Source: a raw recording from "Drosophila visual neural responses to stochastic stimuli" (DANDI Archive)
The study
The authors image neurons of the motion-detection circuit in the optic lobe of living fruit flies with two-photon microscopy while the flies view visual stimuli. They alter ion channel expression in single cell types to ask how the timing of inputs bears on the speed tuning of motion detection.

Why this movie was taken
It is one of many recordings, from a female control fly with no manipulation listed (Mi1_GC6f); others in the set have altered channels in Mi1. Mi1 neurons, excitatory medulla inputs to the direction-selective T4 cells, carry GCaMP6f (grey, brighter when calcium rises; 930 nm excitation). One fluorescence panel; no structure is labelled and the scale is not recorded. The clip covers 0 to 59.69 s in 195 frames, each an average of 4 raw frames (about 0.31 s, taking the stated 13 Hz as correct; the series header says 3 Hz), so faster changes are blurred. It is an excerpt (raw frames 6155-6934 of 11577), and the stimulus shown during it is not stored. Frames appear already motion-corrected, which can leave black margins and jumps; smoothing is 1 px, contrast is fixed and the view may be rotated or mirrored. Horizontal stripes or uniform flicker are probably stray stimulus light.

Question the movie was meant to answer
Does calcium in control Mi1 neurons change over time during a visual-stimulus session, and if so, where and how fast?

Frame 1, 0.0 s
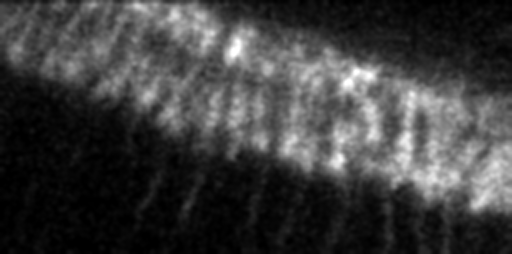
Each medulla column, serving one point in the fly's visual field, contains one Mi1 neuron. Other work shows that photoreceptor signals reach Mi1 largely through lamina neurons such as L1. L1 releases glutamate, which inhibits Mi1, and it hyperpolarizes when light increases, so Mi1 is released from inhibition and depolarizes to ON signals. Calcium then enters through voltage-gated channels, and Mi1 excites T4 dendrites with acetylcholine in layer M10. T4 computes direction by comparing inputs with different timing, so Mi1's response kinetics, set partly by its ion channels, could shape speed tuning. This control fly provides the unaltered reference.

Here the Mi1 array forms a curved band of neuropil, with repeated strands running across it as parallel columns. Signal is concentrated toward both edges of the band, consistent with two arbor layers joined by neurites. Mi1 has dendrites in M1 and M5 and axon terminals in M9 and M10 (PMC5991427), and either pair could look like this. Thin, faint processes leave one side only: they may be axons heading from M5 to M9/M10, or axons arriving at M9/M10 from M5. GCaMP6f is uneven across columns: a few arbors and strands are much brighter than their neighbours. These may hold more calcium, but indicator expression or the optical plane could do the same. One frame cannot separate activity from baseline; repeated rises and falls could.

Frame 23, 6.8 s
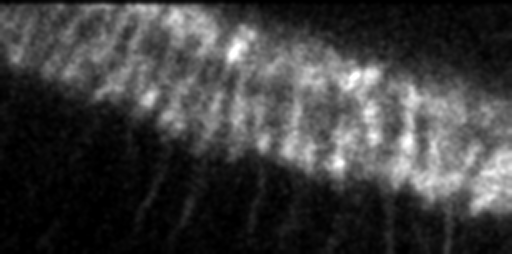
The Mi1 array shows no clear local calcium event over these 6.8 s: no column or layer rises and then decays in a way that stands out from frame-to-frame flicker, and no wave crosses the columns. The whole array does brighten by about 1 to 1.5%, gradually and in both layers, which could be a small shared calcium rise or slight tissue drift. The arbors and strands that were brightest at the start stay brightest, including the outer-edge arbors and the tall strand toward the brighter end of the band. Such a stable pattern makes a brief response at time zero an unlikely cause; uneven GCaMP6f expression, the optical plane or steady differences in resting calcium fit better. Small brightness changes along the strands and fading of the thin processes probably reflect noise or slight focus shifts.

Mi1 is not necessarily silent. In other work, a long full-field flash gives Mi1 a calcium peak that settles to a plateau until the light goes off (PMC6845231, PMC13211874), so a sustained light step would probably have shown here as a lasting rise. If the stimulus instead flickers rapidly, small rises and falls could largely cancel within each 0.31 s average.

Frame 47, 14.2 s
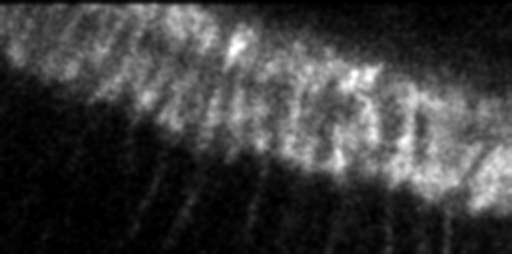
The Mi1 array shows no local calcium event through 14.2 s, but its shared level does move: both arbor layers brighten together to a peak near 8 s and then dim by about 2.5% by 14.2 s. A reversal like this cannot be bleaching alone. Mi1 cells that share a light input could change calcium together this slowly, but tissue drifting through the focal plane or unsteady excitation would also dim every column at once, so the cause is open. The same outer-layer arbors and tall strand stay brightest. Within single columns, brightening lasts no longer than one 0.31 s frame, which fits noise better than GCaMP6f decay, although very small responses could be hidden.

The largest local differences are near the band's bright end. A short strand beside the tall one sharpens and blurs without a lasting trend, and the dark gap bordering the end cluster is distinct at 8.0 s, less so in between, and distinct again at 14.2 s. Because outlines change along with brightness, slight tissue movement through the focal plane, plus noise, probably explains this better than calcium. The thin processes also fade and return, and no brightening travels along them.

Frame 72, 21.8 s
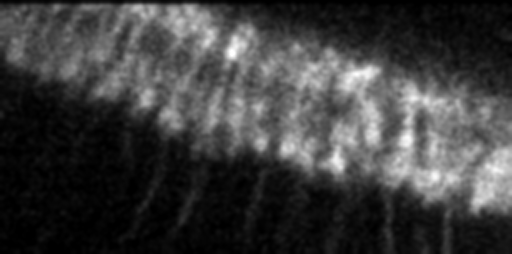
The Mi1 array recovers a little of its shared signal, about 1% between 14.2 and 21.8 s, with no single column or arbor layer rising or decaying on its own. So small and general a change could be calcium common to all columns or a slight shift in focus. The brightest outer arbors keep their rank. The bright swelling low on the tall strand stays in place rather than moving along the neurite, so it is more likely a thicker or branched part of the cell holding more indicator than a travelling calcium signal.

The clearest local change is in the short strand next to it: its thin link to the outer arbor is distinct at 14.2 s, weak from 16.6 to 19.4 s, partly back at 20.6 s and blurred again at 21.8 s. The gap by the end cluster also fills in by 21.8 s. Both probably reflect slight focus shifts.

If the stimulus is a rapid random flicker, as the study's title hints but this clip does not record, ON and OFF responses could average out, leaving Mi1 active around a nearly constant mean.

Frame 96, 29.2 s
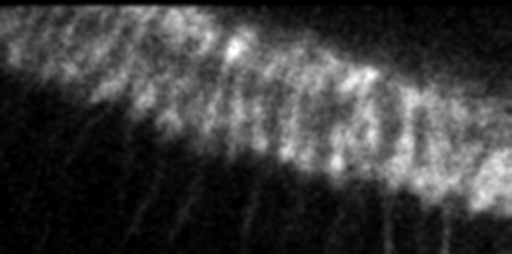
The Mi1 array dims as a whole after a shared peak near 23.7 s, losing about 2.4% by 29.2 s in both arbor layers, while the same outer arbors stay brightest. This repeats the slow swing that peaked near 8 s. A small calcium change common to all columns could produce it, but so could slow drift through the focal plane; steady bleaching cannot explain the rise that came before. Bleaching over this half minute is slight at most.

The best candidate for a local response is the strand just beyond the tall one, toward the band's bright end. It brightens by about 7% at 23.1 s and is back to its usual level one frame later, at 23.4 s. GCaMP6f usually needs a few tenths of a second to lose even half its signal, so a real response should have left some brightness in that next frame. The gap beside the strand also sharpens at the same moment, so noise or a focus shift is more likely. At 29.2 s neurites look diffuse across the array, as expected if the brain moved during the averaged frames.

A faint extra process beneath the dimmer end shows at 24.3, 28.0 and 29.2 s but is hard to see in between, again suggesting slight tissue movement rather than a signal travelling along it.

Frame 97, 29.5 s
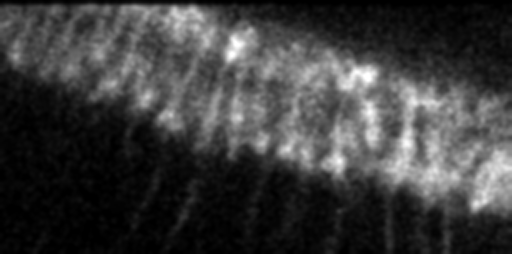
The Mi1 array shows no convincing calcium response across this single 0.31 s step; instead, its neurites come into sharper view almost everywhere at once. Strands toward the dimmer end separate into thin parallel lines, the tall strand narrows, and a side branch near its outer arbor becomes distinct. The short strand next to it changes most, gaining about 10% as it turns from a diffuse patch into a compact, brighter column. GCaMP6f can rise this fast, so a small response there is possible, but calcium entry would brighten a neurite without making it and its neighbours thinner.

Brain movement probably explains more: tissue shifting during the four averaged raw frames would have smeared 29.2 s, and a slight focus change would explain why one thin process appears beneath the inner arbors while another fades. The brightest outer arbors keep their places, and mean Mi1 calcium across the array barely changes.

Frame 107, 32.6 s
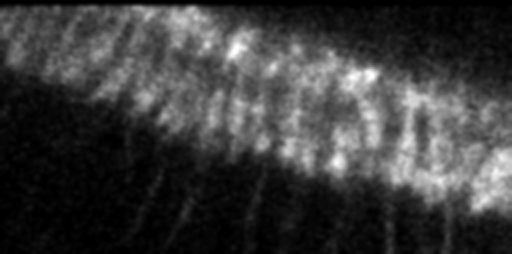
Mi1 neurons hold a nearly level average calcium signal from 29.5 to 32.6 s, after the shared dimming of the preceding seconds: the same outer arbors stay brightest, and neither arbor layer rises or decays in a sustained way.

The short strand beside the tall one is compact and bright at 29.5 s, is back to its usual brightness at 29.8 s, and fluctuates without a trend until 32.6 s, when its upper part again reaches toward the bright outer arbor. Losing the whole rise within one 0.31 s frame is faster than GCaMP6f normally decays, so a calcium response at 29.5 s becomes less likely, though noise leaves some room for a small one. The link also appears and disappears as the strand's outline changes, which suggests a neurite, probably continuous with that arbor, slipping in and out of the focal plane.

The thin processes support this reading. One beneath the middle of the band sharpens at 30.2 s, breaks up, and returns at 32.6 s, while a neighbour fades. No brightening travels along either.

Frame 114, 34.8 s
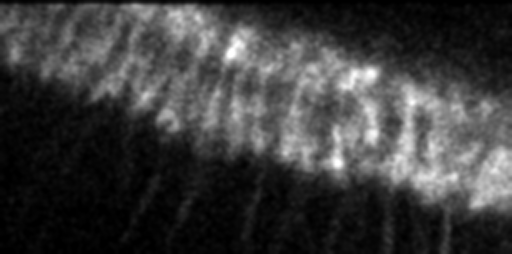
Mi1 neurons keep their average calcium level through 34.8 s, with the same outer arbors brightest and no lasting rise or decay in either arbor layer.

The swelling on the tall strand looks brightest at 33.2 and 34.5 s and weaker at 34.2 and 34.8 s. GCaMP6f could follow small calcium fluctuations at this pace, but the changes are no larger than the flicker elsewhere, and without the stimulus they cannot be tied to light. The swelling stays in place, still fitting a thicker or branched part of the cell.

At 34.8 s, neurites in the middle of the band narrow and separate, and a small loop becomes distinct at the inner edge. Such a shape, resolved in one frame, probably reflects branches of an inner arbor entering focus or being less blurred by movement, as at 29.5 s, rather than calcium entry or growth.

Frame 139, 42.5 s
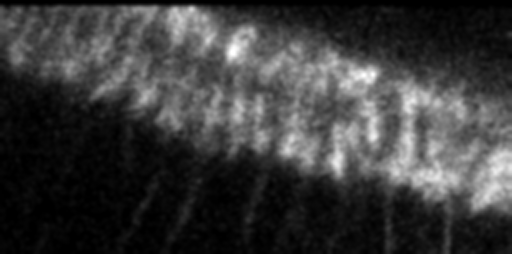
Mi1 neurons lose a little of their shared signal here: after a small rise to about 37.5 s, the whole array dims by about 2.4% by 42.5 s, in both arbor layers and along the whole band. Calcium falling in every column together, for example after a change in overall light, could do this, but a slow shift of the tissue through focus would look the same, and the stimulus is not stored. The same outer arbors and end cluster stay brightest, so no column drives the change.

The tall strand again flickers locally. Its inner half is relatively brighter at 36.0 s, a compact spot appears partway along it at 38.8 s, just after the array was briefly blurred at 38.5 s, and the signal is more even by 40.0 s. A separate spot stands out in the end cluster only at 40.0 s. Neither spot exceeds the usual flicker or spreads through its column, so noise or small focus shifts are more likely than calcium entry.

The small inner-edge loop seen at 34.8 s is gone by 36.0 s, while a ring-like outline appears in a bright outer arbor at 42.5 s. Both fit branches passing through focus, not remodelling.

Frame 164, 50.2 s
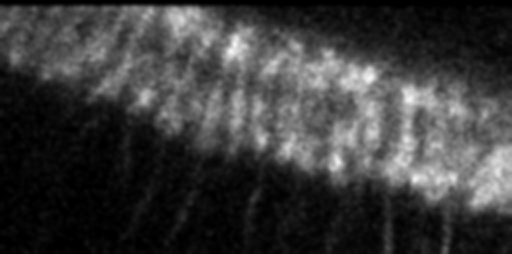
Mi1 neurons stay near the slightly lower level reached at 42.5 s: from then to 50.2 s the array shows no further lasting rise or decay in either arbor layer, and the same outer arbors and end cluster are brightest. A shared change that persists this long is not a single brief ON response.

The tall strand's inner swelling stands out at 43.7, 44.9 and 46.2 s but is weaker between these moments, as at 44.0, 44.6 and 45.8 s. It therefore flickers from frame to frame rather than holding a calcium rise for over two seconds. At 46.2 s the strand is also narrow and a nearby outer arbor resolves into two spots, so sharper focus fits. At 50.2 s the swelling loses about a tenth of its signal and the strand's outer end is the brighter part, but neurites are smeared across the whole array in that frame. Tissue movement probably explains the switch, and the bright spot never occupies positions in between, so nothing shows a signal travelling along the strand.

The ring-like outline of the outer arbor at 42.5 s is lost by 43.7 s, supporting a branch passing through focus. The thin processes also come and go without any travelling brightening.

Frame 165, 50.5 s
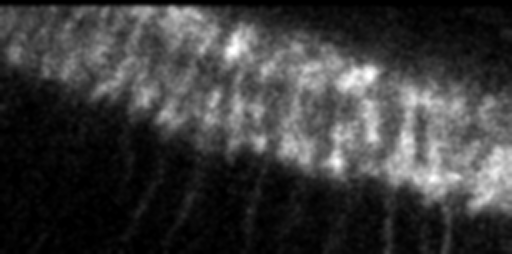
Mi1 neurons return to sharper view in this 0.31 s step, with no convincing calcium response and no change in average calcium across the array. The short strand beside the tall one becomes brighter and more compact, and the bright outer arbor above it gains about 8%. Calcium entering one depolarized cell could brighten both this quickly. However, bright structures elsewhere recover too, including the outer arbor near the middle of the band, which serves other columns, while the dark gaps between strands do not brighten. The short strand itself only regains its usual level.

Brightness moving back from the surroundings into every compact structure is what recovery from movement blur at 50.2 s would produce, whereas a response in one Mi1 cell would stay within its column. The same strand sharpened in this way at 29.5 s.

The tall strand's outer end dims as its inner swelling regains prominence, so the outer dominance at 50.2 s was short-lived. Opposite changes within one neurite also argue against a cell-wide response. The thin processes show no travelling brightening.

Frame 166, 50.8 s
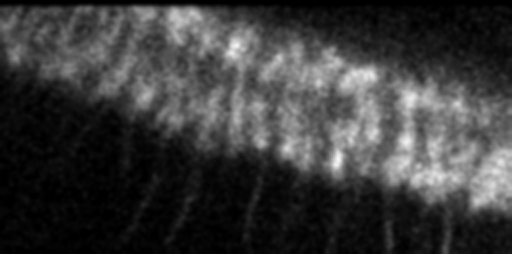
The Mi1 array blurs again at 50.8 s, so the dimming seen here is probably not calcium leaving a single cell. The short strand beside the tall one becomes fainter and more diffuse, and the outer arbor above it loses about 10%, but the unrelated outer arbor near the middle of the band drops by about as much and compact structures fade across the array. GCaMP6f would also be expected to keep part of a real response for at least one more frame. Fine structure that is smeared, restored and smeared again over three frames fits the brain moving.

Nearer the middle of the band, a thin neurite appears to join that other bright outer arbor to the inner layer in an almost unbroken line. Because the frame is blurred, the line may be partly smear along the column or a neurite from a slightly different depth, but it fits columnar neurites connecting the two arbor layers. Average Mi1 calcium barely changes, and no brightening travels along the thin processes.

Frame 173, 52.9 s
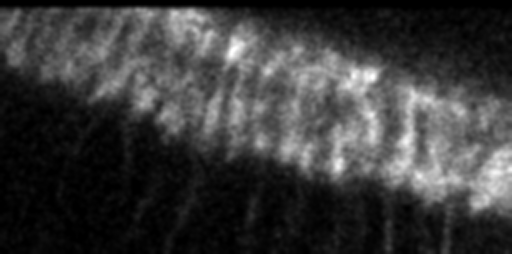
Mi1 neurons still hold a level average calcium signal through 52.9 s, with the same outer arbors and end cluster brightest.

The tall strand's swelling weakens by 51.4 s, forms a compact bright spot at 52.3 s and blends back into the strand by 52.6 to 52.9 s. GCaMP6f could rise this fast, but the spot lasts a single frame, is small, does not spread through the column and resembles earlier fluctuations, so noise or focus is the better explanation.

At 52.9 s, some neurites are easier to resolve than at 50.8 s: the tall strand clearly meets a side branch in its outer arbor, and two thin strands separate beneath the bright outer arbor nearer the middle. That arbor now tapers toward the other strand of the pair, so which neurite it belongs to stays uncertain. Thin processes toward the dimmer end appear while those nearer the middle fade, which fits tissue shifting through the focal plane rather than signals travelling along them.

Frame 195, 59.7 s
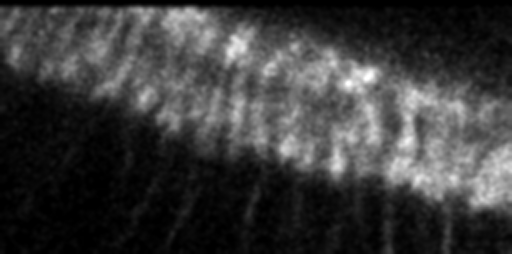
Mi1 neurons end the clip with the same outer arbors and end cluster brightest and no separate trend in either arbor layer. Average fluorescence in the last ten seconds is about 4% below that of the first ten. The tall strand's outer end keeps its brightness while its swelling loses about 4%, so slow drift of the tissue through focus probably contributes, alongside bleaching or a small fall in resting calcium.

Two separate bright outer arbors, one near the middle of the band and one beside the tall strand, both look weaker at 55.1 s. Shared visual input could change calcium in several columns together, but this is the most blurred moment of the clip and compact structures fade across the array, so brain movement explains the paired dimming. Both arbors brighten again in the next frame, and a similar blur follows at 57.5 s.

Over the minute, this control recording shows no response with a measurable time course: local brightenings end within one frame, and the array's slow shared swings stay within about 2 to 3%. That does not mean Mi1 was silent: fast ON responses may be hidden by averaging, and without stimulus timing they cannot be recovered by aligning repeated flashes.

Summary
Each medulla column contains one Mi1 neuron. Other work shows that it is released from L1's glutamatergic inhibition when light increases, depolarizes, admits calcium and excites T4 with acetylcholine. GCaMP6f reports that calcium.

Here the Mi1 array forms two arbor layers joined by columnar neurites, with thin processes leaving one side. The layers may be M1 and M5, with axons heading for M9/M10, or the M9/M10 terminals, with axons arriving. In other flies of this set, Mi1 arbor layers are thin and far apart, unlike this dense band, but the scales are unknown.

No column shows a response. The same outer arbors, tall strand and end cluster stay brightest, and no wave crosses the columns. The whole array does change slowly: it brightens to about 8 s, dims by 14.2 s, peaks again near 23.7 s, and steps down between about 38 and 42.5 s. Each swing is only about 1 to 3%, common to both layers, and the array ends about 4% dimmer. Shared calcium, focus drift or unsteady excitation could cause the swings; bleaching may add to the overall fall.

Brief local changes at 29.5 and 50.5 s, in the short strand beside the tall one, coincide with sharpening of neurites across the array. At 50.5 s the array is sharp between two frames blurred by movement, so the apparent rise and fall there is probably not a calcium response.

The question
The movie answers partly. Local calcium in these Mi1 neurons does not measurably change. Column-sized areas vary by about 3%, and brightenings vanish within one 0.31 s frame, without the decay GCaMP6f should leave. In two other control flies, patches of Mi1 arbor vary by about 9 and 18%, and brightenings do persist into the next frame, so larger signals could have been seen, although movement adds to the largest of these. Here a response below about 10% in one column would be missed.

Slow, array-wide change exists but is small, and its cause cannot be settled. A long full-field light step is unlikely, because other work shows that it gives Mi1 a peak and a sustained calcium plateau (PMC6845231). Rapid flicker, no stimulus, a stimulus outside these columns' view or poor responsiveness all remain possible. No response time course can be measured.

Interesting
First, a few columns stay much brighter than neighbours throughout. Stability is fairly certain; the cause is not. Uneven GCaMP6f expression is likely, but resting calcium could differ between Mi1 cells. Co-expressing a calcium-insensitive red protein, or measuring GCaMP fluorescence lifetime, could help separate these, and the red signal would also show whether the slow shared swings are calcium or focus.

Second, the tall strand carries a swelling that repeatedly regains prominence in the same place, including at 59.7 s. It may be a thicker or branched site, perhaps a synaptic one; I am moderately sure it is structural and unsure about synapses. A z-stack with a Bruchpilot label, or matching to connectome reconstructions, would test this.

Third, a small loop appears at the inner edge at 34.8 s and a ring-like outline in an outer arbor at 42.5 s. Each is brief, so noise could create them, and confidence is low. However, another control fly in this set shows clear, lasting rings in one Mi1 arbor layer, and in larval medulla Mi1 surrounds the R8 terminal (PMC12346307), so rings are plausible. Sparse Mi1 labelling in fixed brains, with photoreceptor or L1 terminals marked, would show what they encircle.

